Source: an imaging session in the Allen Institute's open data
# One picture and a drop of water push the same interneurons of visual cortex in opposite directions

Eight photographs were flashed at a mouse for an hour. The inhibitory neurons of its primary visual cortex answered each briskly when it was new, and for seven of them the extra response was largely gone by the next flash. To the eighth they did not settle. Two thirds of the cells rose and stayed up while it kept repeating, even when the mouse sat still and gave no sign of noticing.

The cells that this picture raised most belong to one end of a slow, loose see-saw between two intermingled sets of interneurons. A drop of water quietens these same cells for about fifteen seconds. The cells at the other end follow the animal's small movements, and sink as it goes still before a lick. All of this comes from one session in one animal that was still learning its task.

## The circuit and the experiment

Cortical inhibition comes from several families of neurons. From other work, parvalbumin cells follow local excitation quickly and inhibit the cell bodies of excitatory neurons. Somatostatin cells inhibit dendrites. VIP cells, common in the shallow layers, mainly inhibit somatostatin cells and are inhibited by them in return. Layer 1, just under the surface, holds further types that receive long-range input.

In this 19-week-old male, all these families were targeted with the calcium indicator jGCaMP8s. They could be watched together but not told apart, so every family name attached to a cell below is a guess. Two-photon imaging covered eight planes, 30 to 314 µm deep, in a column 400 µm wide, about eleven times a second. The account rests on 290 cell bodies away from the edges of the field. Activity is given as percentage change in fluorescence (ΔF/F), and differences are in percentage points. "Shallow" means 30–156 µm and "deep" means 242–314 µm.

The mouse sat head-fixed on a running wheel. A picture appeared for a quarter of a second, followed by half a second of grey. It repeated for typically ten seconds and then changed. Licking just after a change earned 10 µl of water. This was a training stage, and the mouse was poor at it. It reported 52 of 271 changes (19%), with a median delay of 0.58 s, and licked at 6% of comparable repeats. After about 42 minutes it all but stopped. It ran for only 3% of the hour, so this is mostly the cortex of a stationary, though often fidgeting, animal.

## Most interneurons follow the flashes, and a change more than doubles the response

Flashes excited 242 cells (83%). They suppressed about 20, only half of which dipped clearly before the glow of surrounding nerve fibres was subtracted. The population began to rise within a tenth of a second and peaked at about 0.3 s. A repeated flash gave deep cells a response of about 5 points and shallow cells half that.

Tuning was broad. The typical excited cell gave more than half its best response to four or five of the eight pictures, and fewer than one in twenty did so for a single picture. Even so, the pattern across cells identified the picture on 68% of single held-out flashes, where chance is one in eight.

A change of picture raised the mean response from 3.7 to 8.4 points without any licking. It significantly strengthened 213 cells and weakened none. Most of the extra response was gone by the second flash. The likely cause is that interneurons pool many excitatory neighbours, whose responses adapt to a repeated picture and are fresh for a new one.

## One picture holds the shallow interneurons up

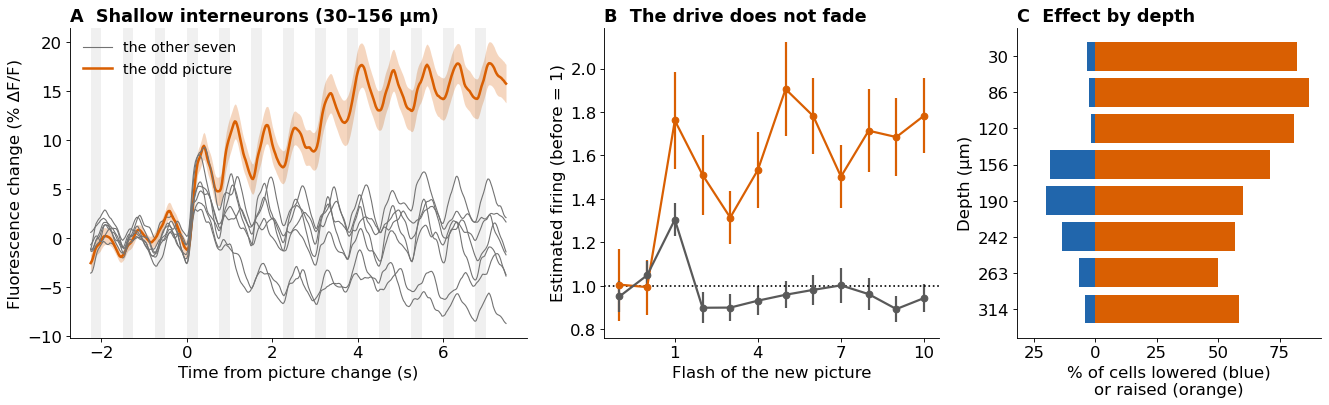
Between 4.5 and 7.5 s after one particular picture arrived, the shallow interneurons stood 16 points above their earlier level (panel A; grey stripes are flashes, and error bands throughout are standard errors). The other seven pictures left them between 6 points below and 4 above. The rise appeared in 28 of 31 unrewarded episodes of this odd picture.

Compared with the other pictures, it raised 201 of the 290 cells. No other picture raised more than 37, although one lowered about 80 relative to the remaining six. Sliding the picture labels along the session never raised more than two. The odd picture reached 80% of shallow cells and 55% of deep ones (panel C). It also lowered 26 cells, 20 of them in a band 156–242 µm down. These cells answered its first flash with only 5 points, against 11 for other new pictures.

The drive does not fade. Firing estimated from the calcium signal jumped to about 1.8 times its earlier rate on the very first flash, sagged to 1.3 on the third, and was 1.7 times on flashes seven to ten (panel B). With other pictures it rose to 1.3 times and was back down by the second flash. This estimate takes calcium to clear in about two seconds, in which case the slow climb is largely calcium accumulating. If it clears in a second or less, firing itself builds over the first five flashes. Recovery was slow too. About six seconds after the picture had been replaced, the raised shallow cells kept some 40% of their excess, part of which may be lingering calcium.

Running and licking do not explain the effect. The wheel moved no more during this picture than during the others, and the rise was just as large in 14 episodes with no licking and an almost motionless wheel. The glow of surrounding fibres rose as well, but its pattern was unrelated to which cell bodies rose (correlation −0.07). The same cells were affected in both halves of the hour (0.78).

Why this picture? The set is matched in mean brightness and normalised in contrast (Garrett et al., 2020, eLife), but the patch of each picture seen by this small column need not be. VIP cells are known to prefer weak, low-contrast input, and somatostatin cells strong input (Millman et al., 2020, eLife). My guess is that the odd picture offers this column something that drives somatostatin cells poorly, freeing the many interneurons they normally restrain. The pictures were not available to check this, and a change in gaze or pupil peculiar to this picture cannot be excluded.

## The network has a common tide and a loose see-saw

During viewing of the other seven pictures, with no licking or running, the interneurons still fluctuated together in two main ways.

The larger is a common tide, in which 98% of cells rise and fall in the same direction. It accounts for a fifth to a quarter of the flash-to-flash variation left after allowing for picture and slow drift. It rises with small fidgets of the wheel (correlation 0.6), and the cells that ride it most are those most raised by running (0.80), so it probably reflects movement and arousal. Running itself raised 247 cells (85%) and lowered only a handful. It also multiplied the flash response about 2.4 times, although that figure rests on just two minutes of running. This fits earlier evidence that, with something on the screen, locomotion can boost both VIP and somatostatin cells (Dipoppa et al., 2018, Neuron).

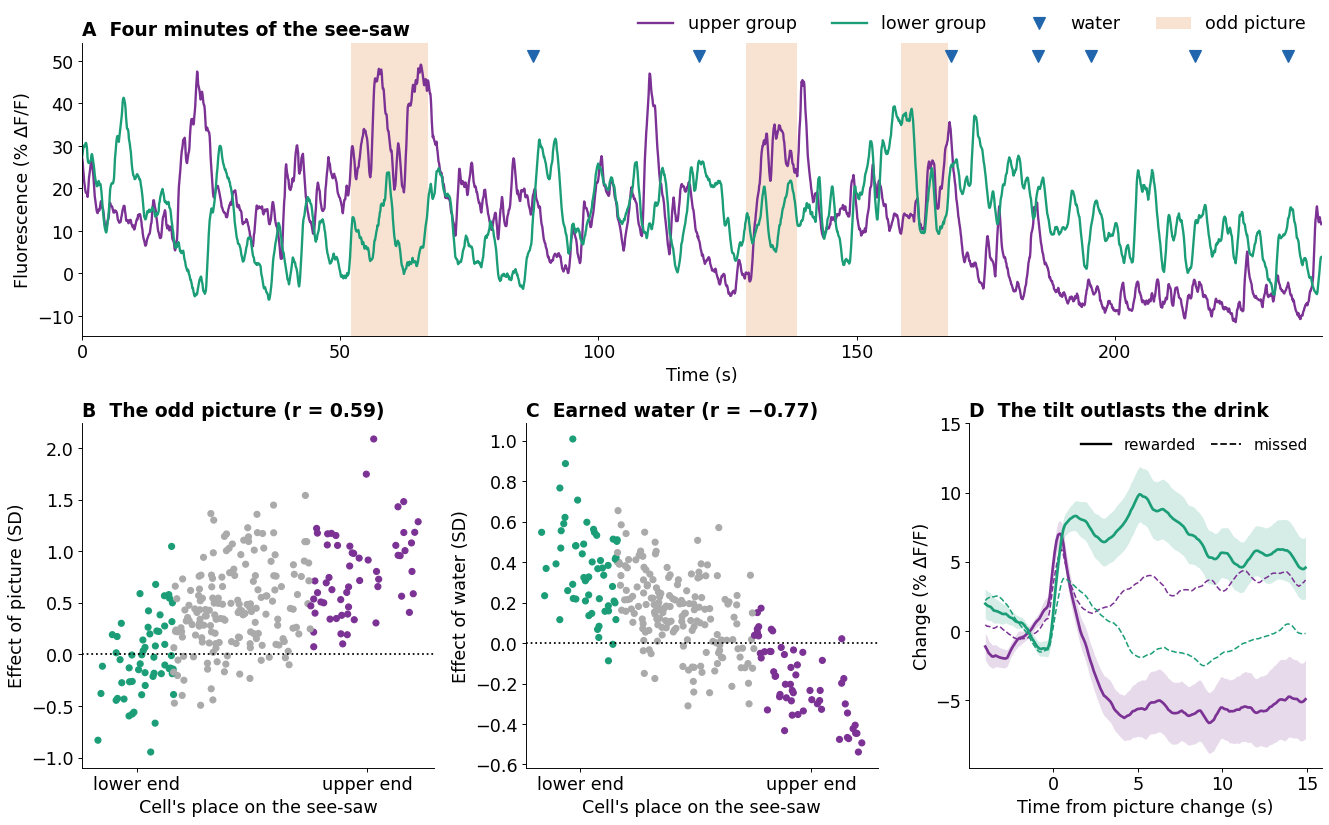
The second pattern accounts for 10% and sets roughly half the cells against the other half. The 58 cells at each extreme are called here the upper and lower groups, because their median depths are 120 and 190 µm. Their depth ranges overlap widely. Of the 28 cells in the topmost plane, in layer 1, 13 belong to the upper group and only one to the lower. The groups trade places over seconds to tens of seconds (panel A).

Cells kept their positions on the see-saw between earlier and later parts of the session (correlation 0.87). The same pattern was present in uncorrected fluorescence and bore no relation to position across the field. The two ends are closer to independent than opposed, however. Pairs within the upper group correlated at 0.37 on average, pairs within the lower group at 0.29, and pairs across groups at only −0.06. The cells also form a continuum, with no gap between two camps.

Fidgeting separates the groups sharply. The lower group tracked small wheel movements (correlation 0.77), while the upper group did not (0.01). Yet the same pattern persisted when the wheel was almost motionless (0.94), and the two group averages were then mildly opposed (−0.24).

The odd picture played no part in defining the see-saw, yet a cell's position predicted how that picture would affect it (0.59; panel B, in units of each cell's standard deviation). The picture raised 55 of the 58 upper cells, by 21 points on average. It left the mean of the lower group unchanged, lowering about a third of those cells and raising fewer. So it lifts the tide and one end of a pattern that the network already produces. Two other pictures worked more weakly along the same axis, one in each direction.

Mutual inhibition between VIP and somatostatin cells could generate such a pattern. The depths suit an upper group of VIP and layer 1 cells and a lower group rich in somatostatin cells. Molecular subtypes of interneuron are known to differ systematically in how they follow brain state (Bugeon et al., 2022, Nature). But two sets of cells following different outside signals would look the same, with no connection between the groups.

## Water tips the see-saw the other way

In the two to six seconds after a rewarded change, 88 cells were more active than after a missed change and 27 were less active. A cell's position on the see-saw predicted the outcome closely (−0.77; panel C above). After the brief visual response shared by both groups, the upper group fell 7 points below its level on missed trials and the lower group rose about 7 above, allowing for where each started.

The mouse typically finished drinking in three seconds. The upper group was still about 8 points below missed trials 10–15 s after the change, on trials with no further reward (panel D). The difference was no longer reliable after 20 s. Rewards in quick succession could keep this group low for a minute, as at the right of panel A.

This is not a pure reward signal. The lower group also rose by 9 points when the mouse merely twitched the wheel, and wheel movement could account for its rise after water. Wheel movement did not account for the fall of the upper group. Brief unrewarded bouts of licking tipped the see-saw in the same direction, leaving a quarter to a third of the effect a few seconds later. Thirteen free, half-size drops that the mouse drank gave a tilt similar to earned ones, with too few trials for certainty. Water and the long licking that goes with it cannot be separated here.

The direction is unexpected. During early learning of an auditory task, reward activates most VIP cells across the cortex, including visual cortex (Szadai et al., 2022, eLife). Here the group that otherwise looks most like VIP cells was quietened. Perhaps it consists largely of other shallow types, or drinking in this task ends a state of watchful waiting that keeps these cells active.

## The cells register missed changes, and lean as the mouse goes still to lick

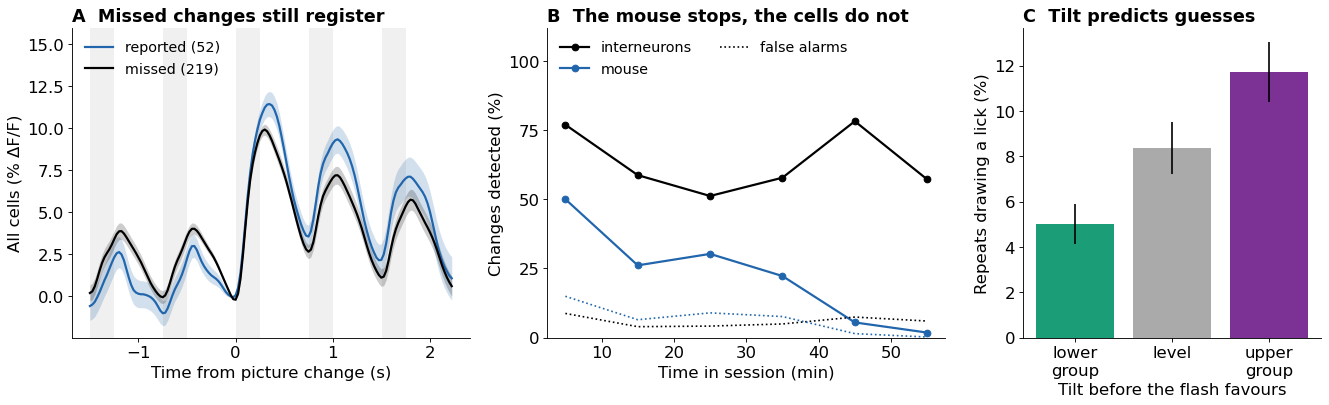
The interneurons registered changes that the mouse let pass (panel A). Reported changes gave a slightly larger response on average. Once picture and time in the session were matched, the response in the first 0.3 s did not differ detectably between reported and missed changes (p = 0.68).

A simple weighted sum of the cells, tested on held-out stretches and allowed the same overall false-alarm rate as the mouse, detected 63% of changes against the animal's 19%. It caught 60% of those the mouse missed. In the last 18 minutes the mouse reported 3 of 102 changes, while the cells still flagged two thirds of the rest (panel B). Much of this learner's failure therefore probably lies in motivation or in how later areas use the signal.

While the mouse was still working, it licked at 150 of 1,794 repeated flashes that followed a pause in licking. These were guesses, since nothing had changed. It guessed on 11.7% of flashes in the third of cases when the see-saw leaned most toward the upper group beforehand, and on 5.0% in the opposite third (panel C). That comparison allows for picture, time in the session, the latest wheel movement and time since the last lick and reward.

The body gave a better warning, however. The mouse tended to go still for about two seconds before a guess, and the lower group sank as it did. It guessed on 14% of flashes in the stillest third of cases and 4% in the most restless. Given a fuller history of movement, licking and reward, the tilt added little to the prediction. Correct reports were also preceded by a quieter lower group, which stillness could account for. Repeats that drew a guess evoked a larger early response too, 3.9 points against 2.3, even when the lick was still at least 0.2 s away. That may be the first sign of the movement itself.

The see-saw may thus track a cycle in which the mouse settles, acts and is reset by acting. The tilt is unlikely to cause the lick. The odd picture pushed hard toward the upper group, yet its repeats drew no extra guesses (4.5%, against 5.8% overall). More probably, signals about movement and readiness from elsewhere in the brain converge with the visual input on the same interneurons.

## Activity is dense, and almost no cell is indifferent

These cells mostly wander up and down continuously, without long silences. Large excursions, at least four times the frame-to-frame noise, came 1.6 times a minute in the median cell, and about four times a minute in the brightest third, where they are easier to see. They typically rose about 60 points and lasted 2.2 s at half height, so they probably represent spells of raised firing and not single spikes. Only two cells had strongly sparse traces, with rare tall peaks on a flat floor.

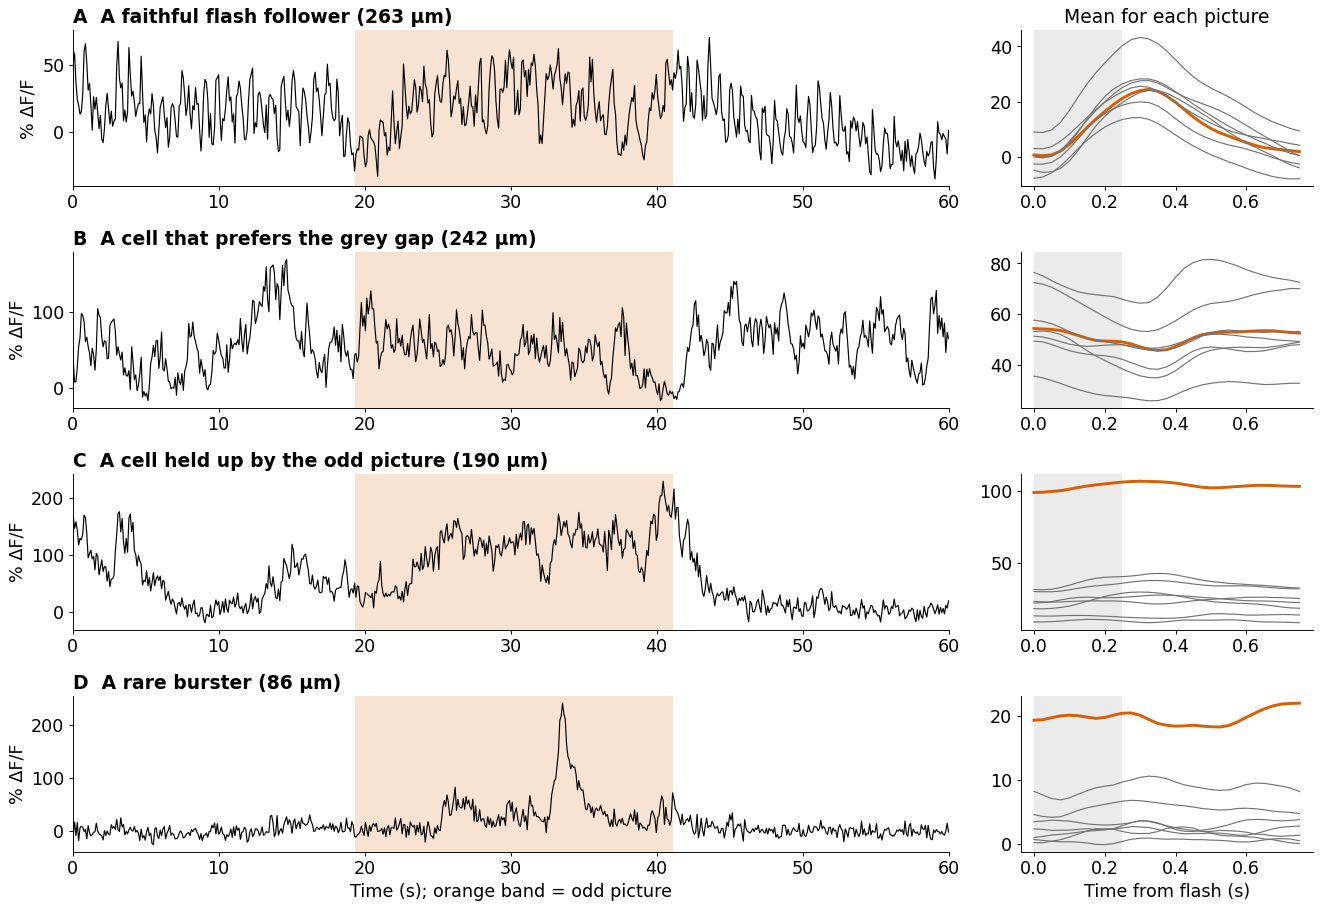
Four extreme cells, shown over the same minute, mark out the range. A deep cell (A) rose on 95% of all 4,796 flashes, typically by 26 points, and answered every picture. Such fast, indiscriminate following is what one expects of a parvalbumin cell. Another deep cell (B) dipped with the flash and recovered in the grey gap, even in uncorrected fluorescence.

Suppression by the picture is the known signature of VIP cells in mice long familiar with these images, whereas novel images excite them (Garrett et al., 2020). It was rare here, and almost absent from the upper group. This might reflect the early stage of training. It might equally be another sign that the upper group is not simply VIP cells.

The third cell (C) barely followed individual flashes but sat at 107% ΔF/F during the odd picture, against 22% for the others. The fourth (D), one of the two sparse cells, produced only 11 large bursts in the hour. Six fell during the odd picture, which made up 11% of the flashes. The other sparse cell, in layer 1, placed 13 of its 39 bursts there. Both behave as if they were normally held below threshold and occasionally released.

Some 20 to 30 cells, most of them shallow, had no net response to the average flash. Yet the odd picture raised about four in five of them, and so did running. A few showed no flash response, no picture preference within the flash and no response to change, and all but one of those still shifted slowly with the odd picture. That one cell in 290 responded to nothing shown, and it responded to running. Interneurons that look blind over a quarter of a second can carry visual information over several seconds.

## What remains open

The session shows that a picture and a drink move one set of mostly shallow interneurons in opposite directions, while an intermingled set follows the animal's small movements. It does not show what that does to excitatory neurons, which were not recorded. If the upper group does release dendrites from inhibition, the cortex would be most open to input while the mouse waits to act and least open just after it drinks. That is a guess. Molecular identification of these cells would test the proposed families, and imaging a neighbouring column would show whether the odd picture is special to the whole cortex or only to this patch.

